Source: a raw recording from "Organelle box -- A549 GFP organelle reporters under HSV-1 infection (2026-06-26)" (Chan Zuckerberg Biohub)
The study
Live human A549 lung adenocarcinoma cells, each well carrying one GFP-tagged organelle marker, are left uninfected or given mCherry-tagged herpes simplex virus 1 (HSV-1) at MOI 3 and imaged by spinning-disk confocal every 3 h.

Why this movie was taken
It is one of 32 infected fields (wells B4, C4) with this marker, beside 9 uninfected fields (well A4); it was not chosen for what it shows. Fields of one well may overlap and are not independent replicates. Top left: GFP-tagged ACTB (actin cytoskeleton marker), a maximum projection that may not span the cells' whole depth. Top right: label-free phase, reconstructed from brightfield. Bottom left: the virus's mCherry, which fills infected cells. Bottom right: Hoechst (DNA). These last three are single planes. Seven frames, at 0, 3, 6, 9, 12, 15 and 18 h after virus was added; 0.352 µm per pixel. Cells can move, divide or detach unseen between frames. Fluorescence is reduced in size and shown at fixed contrast with gamma 0.7, so the brightest parts can saturate; bleaching, drift and focus are uncorrected.

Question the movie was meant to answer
Do the actin marker, cell shape, nuclear DNA stain and viral mCherry signal change over 18 h after HSV-1 is added, and if so when and in which cells?

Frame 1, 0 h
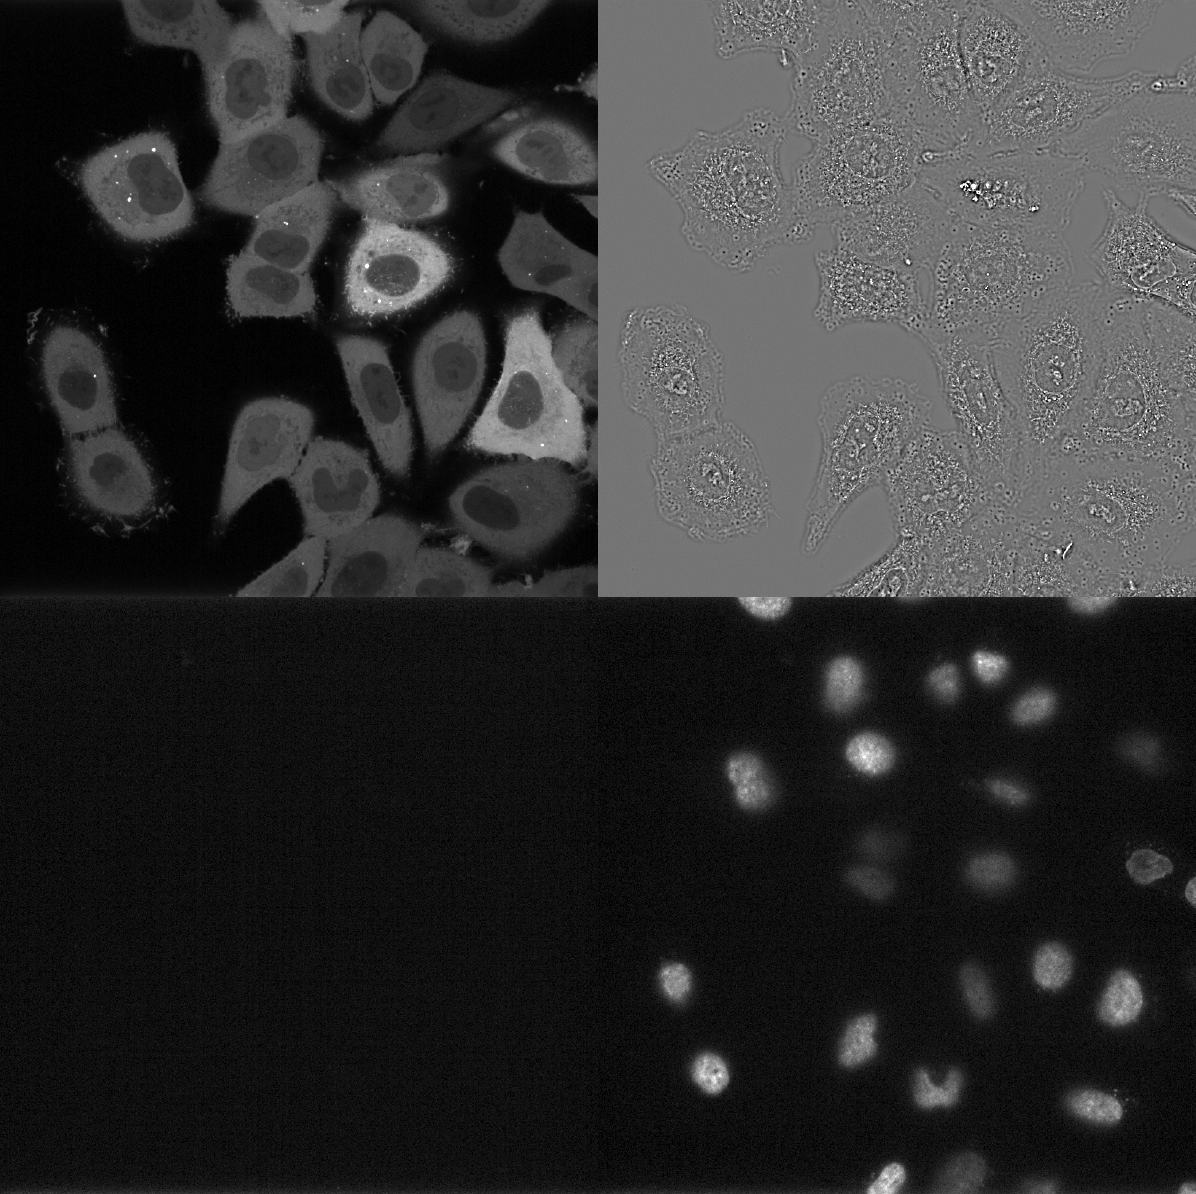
These A549 cells are flat, lung-derived epithelial tumour cells, and at the moment virus is added they look like a healthy interphase sheet with open gaps. Actin cycles between soluble monomers and filaments that support the cell edge, adhesions and contacts. Here GFP-ACTB mostly fills the cytoplasm evenly, is dimmer in nuclei, and marks fine spikes at free edges and between neighbours, probably filopodia or retraction fibres. Few stress fibres show, perhaps because much of the tagged actin is soluble or because the projection misses the base: phase shows thin skirts of cytoplasm extending beyond the GFP-bright bodies. A few cells express far more reporter, and some carry bright puncta of unknown nature. These differences precede infection, so each cell is best compared with itself.

Nuclei have textured, interphase DNA; one is horseshoe-shaped and another lobed, irregularities that cannot be blamed on the virus. Some look dim simply because they lie out of the single Hoechst plane.

In other work, HSV-1 capsids travel to nuclear pores, viral genes switch on in sequence, replication compartments displace chromatin, and cells eventually round. No mCherry is detectable yet, as expected before viral expression; its appearance will report expression, not entry.

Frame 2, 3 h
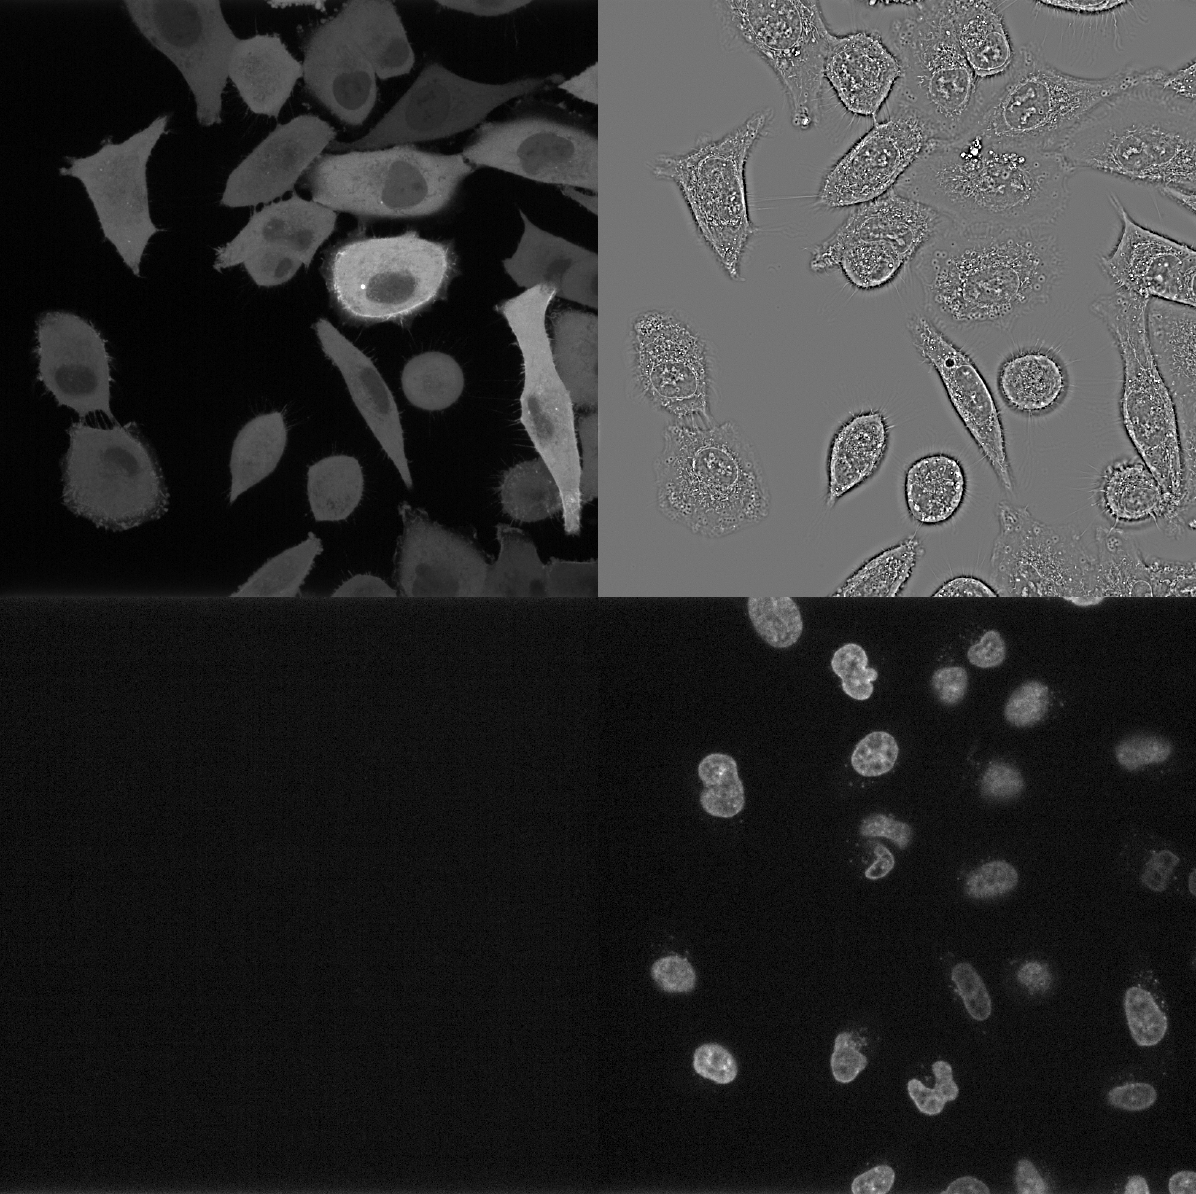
Many cells have lost spread area and pulled apart, so that GFP-ACTB covers about 42% of the field against 53% at 0 h, while others, including the isolated pair, stay broad. The teardrop cell and its horseshoe-nucleus neighbour have become compact. A bright reporter cell has narrowed into a strap, and a slender cell in the middle of the field is now a thin spindle beside a nearly circular neighbour. Fine GFP-ACTB strands bridge newly separated neighbours and fringe the shrunken bodies, which supports reading many of the spikes as retraction fibres, left where adhesions hold as the edge withdraws. Actomyosin contraction, weakened adhesion or both probably drive this. The brightest cell now has a stronger actin rim, suggesting cortical enrichment.

Rounded cells lose much of their dark nuclear shadow, probably because thicker cytoplasm overlaps the nucleus in projection. Their DNA is not condensed into chromosomes, so mitosis does not explain the rounding. Several nuclei look more lobed or sharply rimmed, including the spindle's, but shape change and focus could contribute.

mCherry is still undetectable, yet in three uninfected fields imaged alike cells spread over the same 3 h instead of retracting. The contraction is therefore probably a response to the virus or its inoculum that precedes the reporter, rather than to imaging; whether those wells received a mock inoculum is not stated.

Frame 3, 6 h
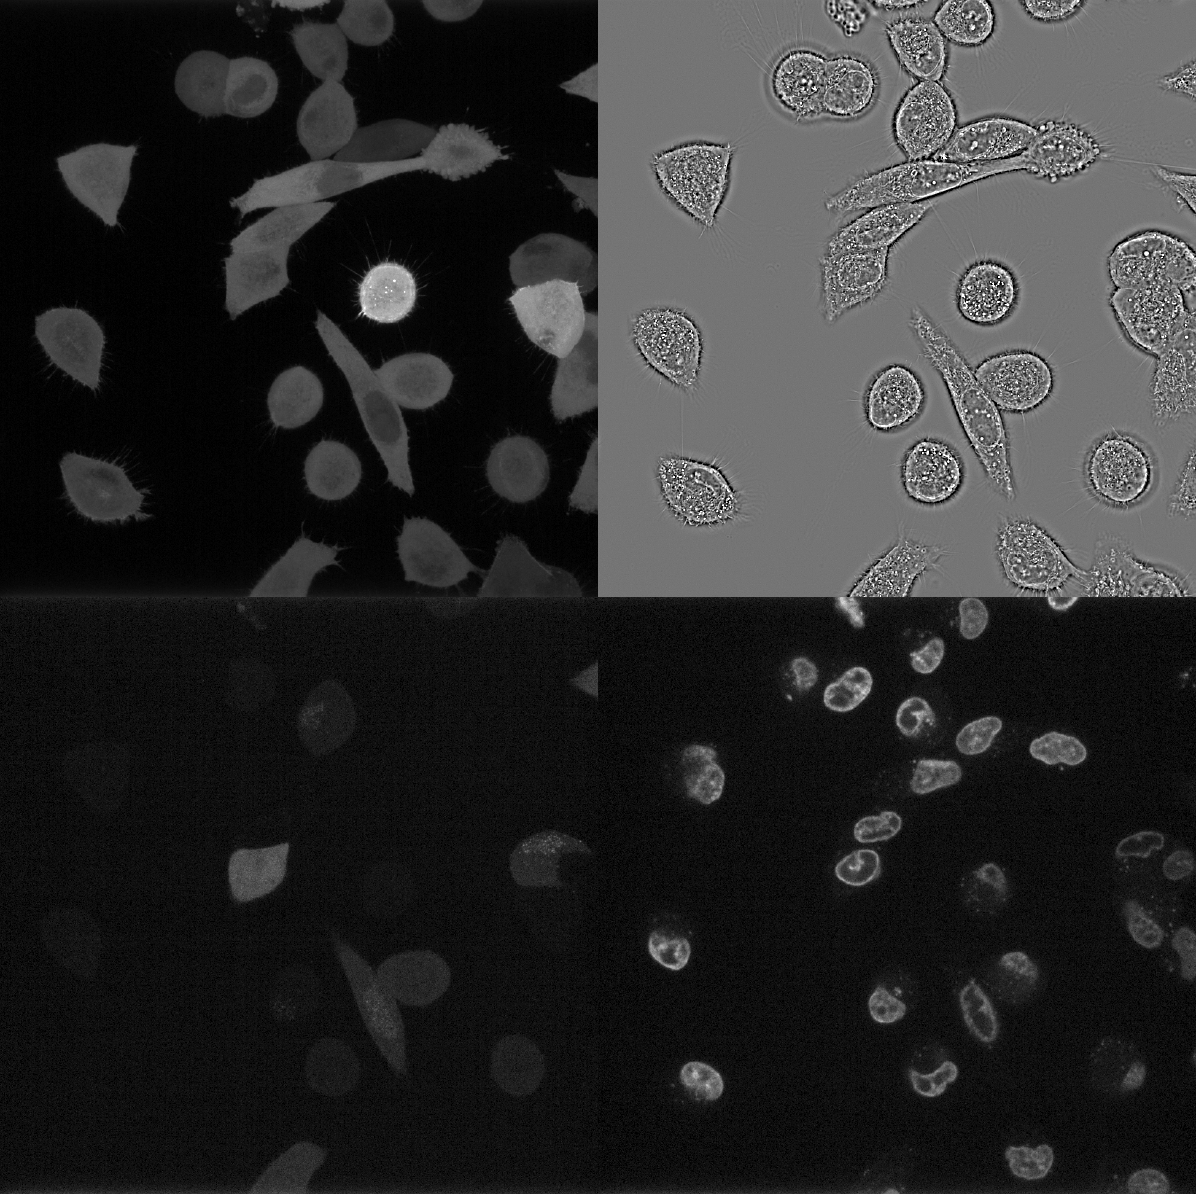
Viral gene expression has now become detectable, unevenly: mCherry fills one cell of the central adjoining pair strongly, others weakly, and many barely or not at all. Differences in virus dose, entry time or cell state could explain that spread. In the spindle, an uppermost-cluster cell, the far-cluster cell and, faintly, the teardrop cell, fine mCherry grains already sit inside the nucleus, within its chromatin-poor interior.

Meanwhile retraction has spread through most of the sheet, leaving GFP-ACTB over about 27% of the field. The isolated pair has shrunk and separated, and the brightest GFP-ACTB cell has rounded into a ball with long radial fibres, probably still anchored where it was spread. Its mCherry is barely detectable, whereas the mCherry-positive spindle, a different cell from the bright strap of 3 h, stays elongated, so rounding does not track reporter level. The spindle's neighbour, already round at 3 h, is now positive. Uninfected fields have meanwhile spread further, to about 66–77% cover, which favours an infection effect over imaging stress.

In the strongest mCherry cell, DNA forms a rim around a dark interior with a central clump; the spindle's nucleus is also rimmed. This fits replication compartments pushing chromatin outward, though they are unlabelled and similar patterns occur in mCherry-dim cells, including the strongest cell's partner.

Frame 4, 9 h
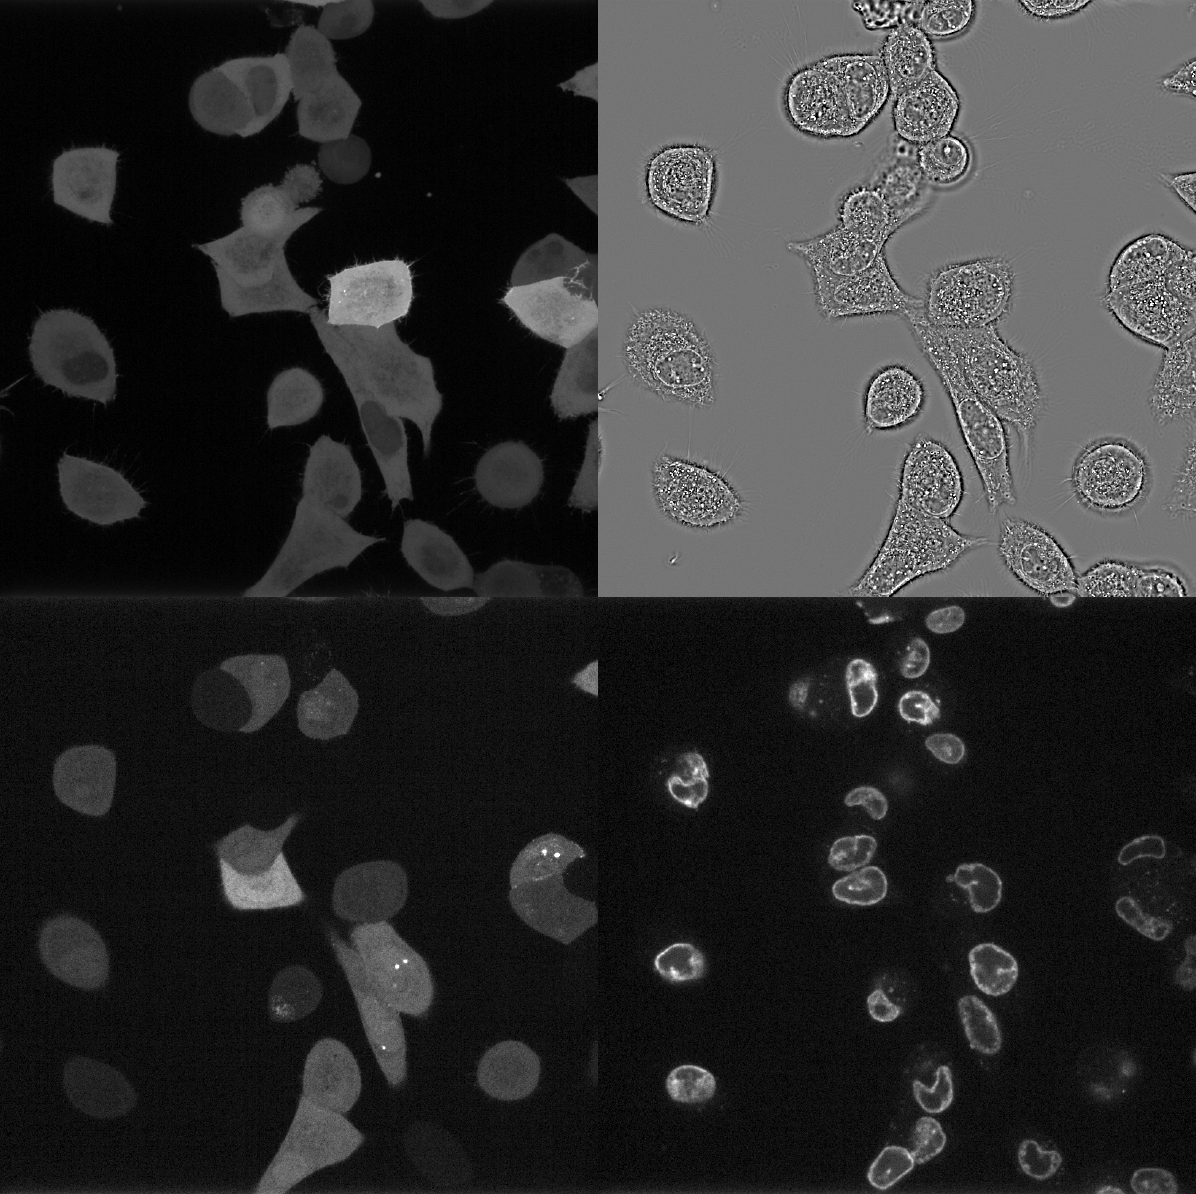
Viral gene expression has spread to most cells, yet several infected cells are regaining spread area. mCherry now fills both partners of the central pair and, more weakly, the brightest GFP-ACTB cell; the teardrop cell is weaker still, apart from grains in its nucleus. The brightest GFP-ACTB cell has reopened from a ball into a polygon of nearly twice the area with short edge spikes, and the spindle's formerly round neighbour has apparently flattened into a sheet with a tail. The rounding I described at 3–6 h was therefore partly reversible, not steady collapse. Rebuilt adhesions and actin-driven protrusion probably restore the area. Because uninfected fields never contracted, this looks like a later phase of the infected cells' response, although recovery from the inoculum is not excluded.

Rounding still does not track mCherry: one positive cell stays round, while the long cell above the pair and its spiky partner appear to have balled up without clear mCherry. The long cell's nucleus is in the plane and its body indents the mCherry of the partner beneath, so it is probably truly late in expressing; the spiky cell's blurred nucleus may lie above the plane.

More nuclei show rimmed DNA with cleared interiors, including in the respread cells, strengthening the case for replication compartments. Bright mCherry puncta now stand inside the cleared nuclei of the spindle, the sheet-like cell and the far cluster; their identity is unknown.

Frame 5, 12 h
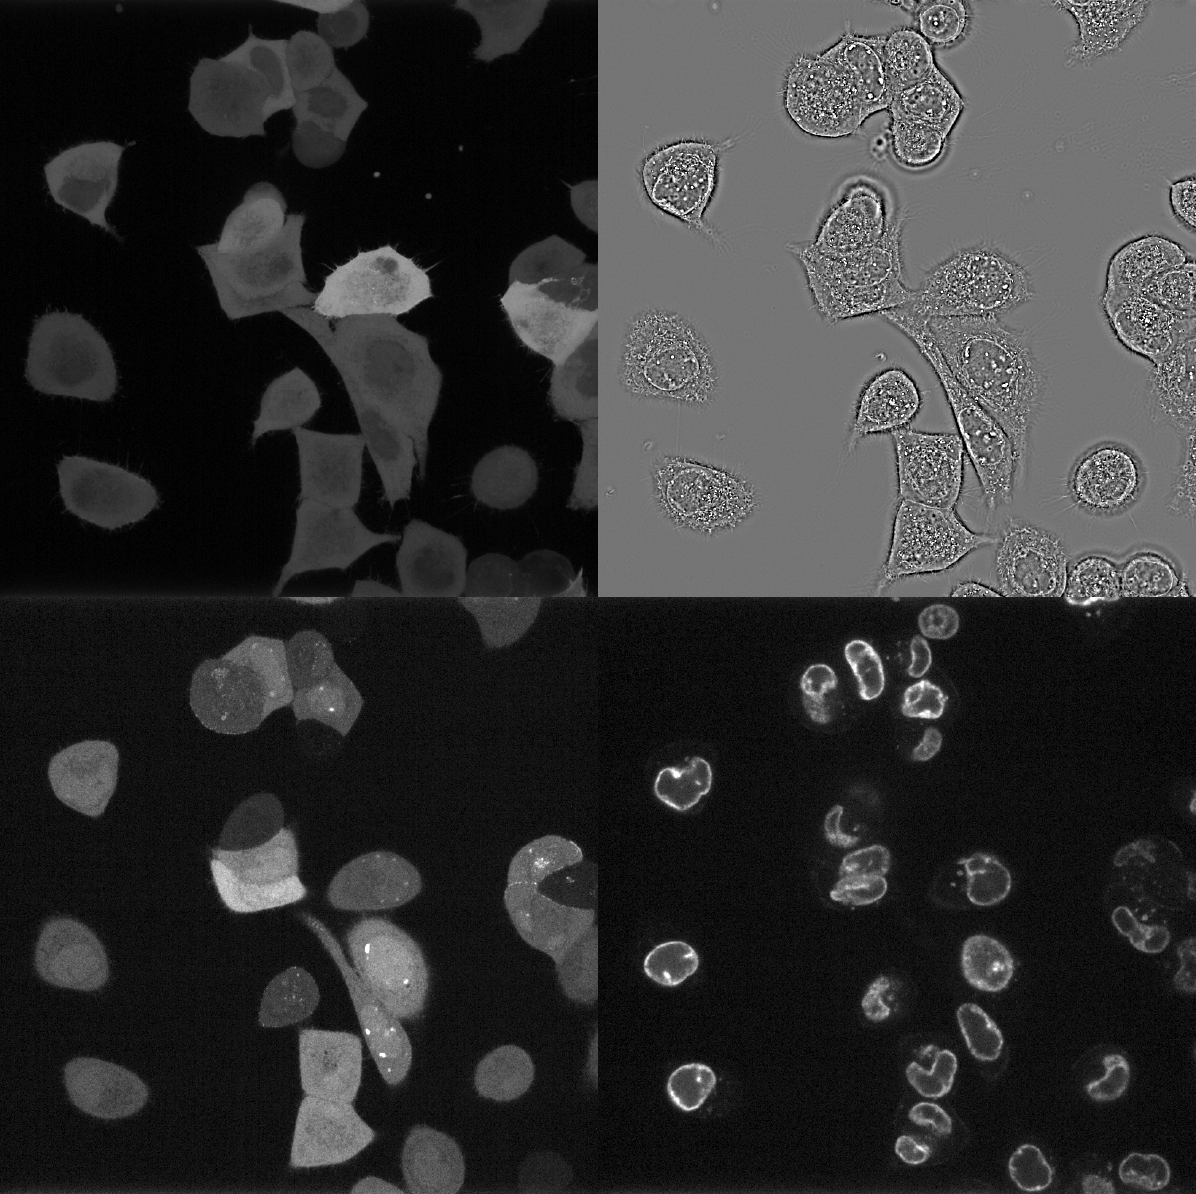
Infected cells are making more viral product while still respreading. mCherry has strengthened in most cells, including the isolated ones and the upper partner of the central pair, and a weak signal now appears in the overlapping cell above that pair. The uppermost cluster and the cells below the teardrop cell have flattened into polygons with straight shared borders, so actin-driven spreading and adhesion still work despite viral expression; one infected cell remains round.

The distribution of mCherry is changing too. It is now clearly enriched over the nucleus in the respread sheet-like cell and an isolated cell, and the bright nuclear puncta have grown in number, notably in the spindle. Smaller puncta line one cell–cell contact and a round cell's rim. These could be viral assemblies or reporter aggregates.

More nuclei, notably in isolated cells, have chromatin reduced to a rim around a cleared interior, as expected from expanding replication compartments. The sheet-like cell had such a rim at 9 h and now looks more evenly filled. The single plane probably grazes the chromatin shell of its flattened nucleus, so one frame of filled stain should not be read as missing or reversed clearing.

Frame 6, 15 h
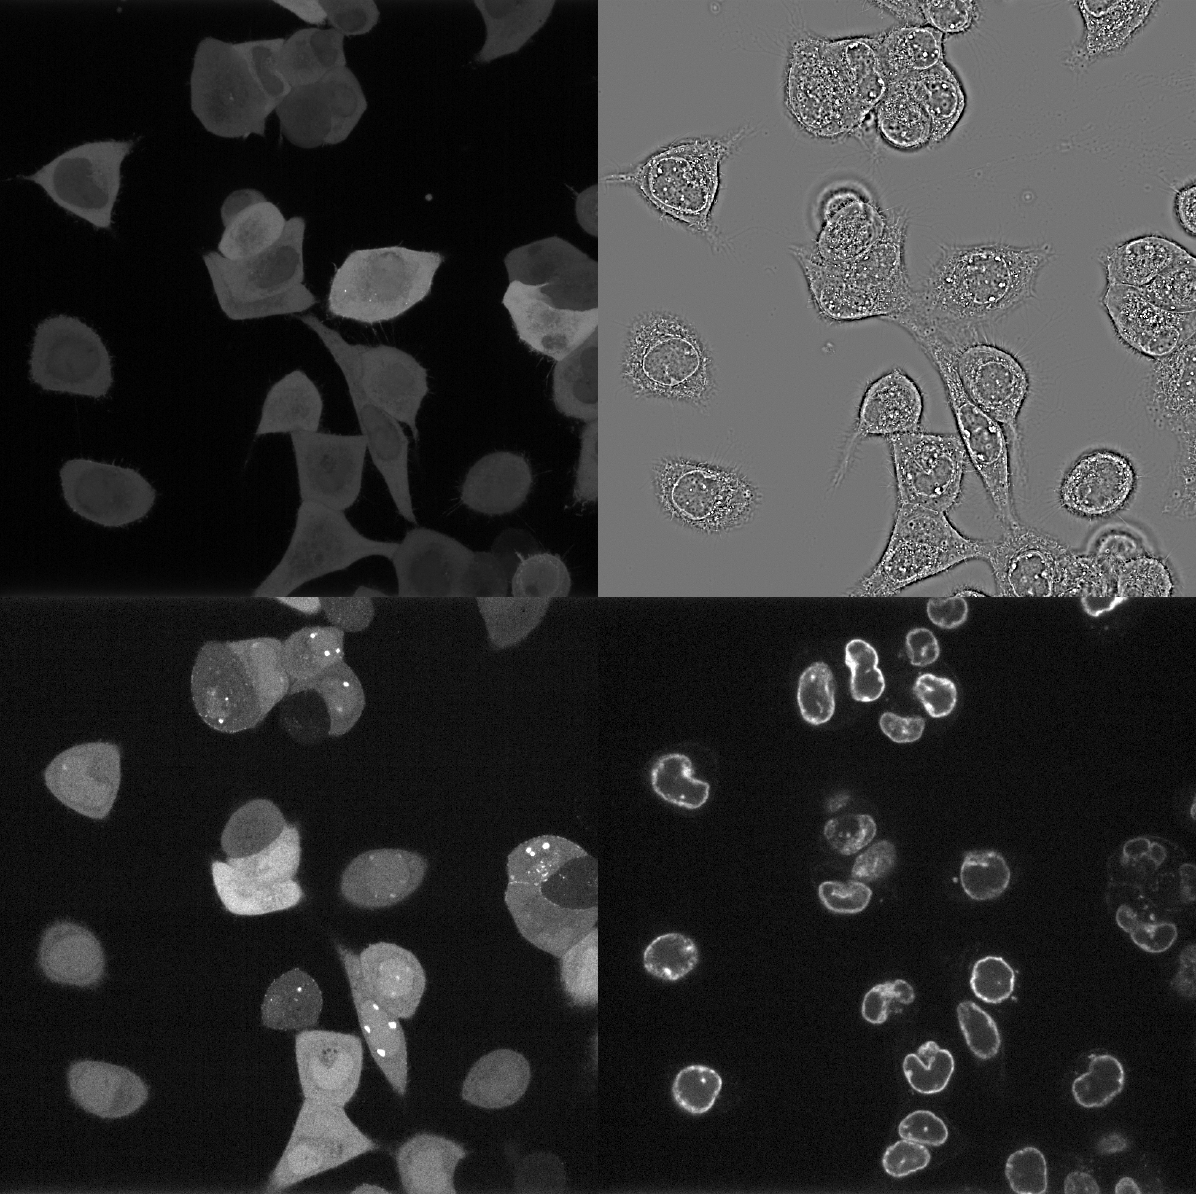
Infection is advancing inside the nuclei while cell shape keeps changing in both directions. The once round cell and the cell with the heart-shaped nucleus now have clearer chromatin rims, as expected if replication compartments expanded there. The sheet-like cell again shows the thin rim and cleared interior it had at 9 h, so its filled look at 12 h was probably a matter of plane. It has also contracted to a compact body with a trailing tail, so its respreading was temporary; weakened adhesion or renewed contraction could explain this.

Elsewhere spreading continues: an isolated cell has extended a thin process, and the persistently round one is now oval.

Nuclear mCherry enrichment is clearer, notably below the teardrop cell, where mCherry-poor spots sit in the notch of a heart-shaped nucleus, probably a juxtanuclear organelle cluster. Bright puncta have grown or multiplied in the spindle, the uppermost cluster and the far cluster, but not in the sheet-like cell, where they are weaker. The brightest GFP-ACTB cell has dimmed by about a quarter. Typical signal in uninfected fields also drops by about 9–17% over this interval, so imaging or bleaching explains part of it; thinning and viral shutoff of host expression could add to it.

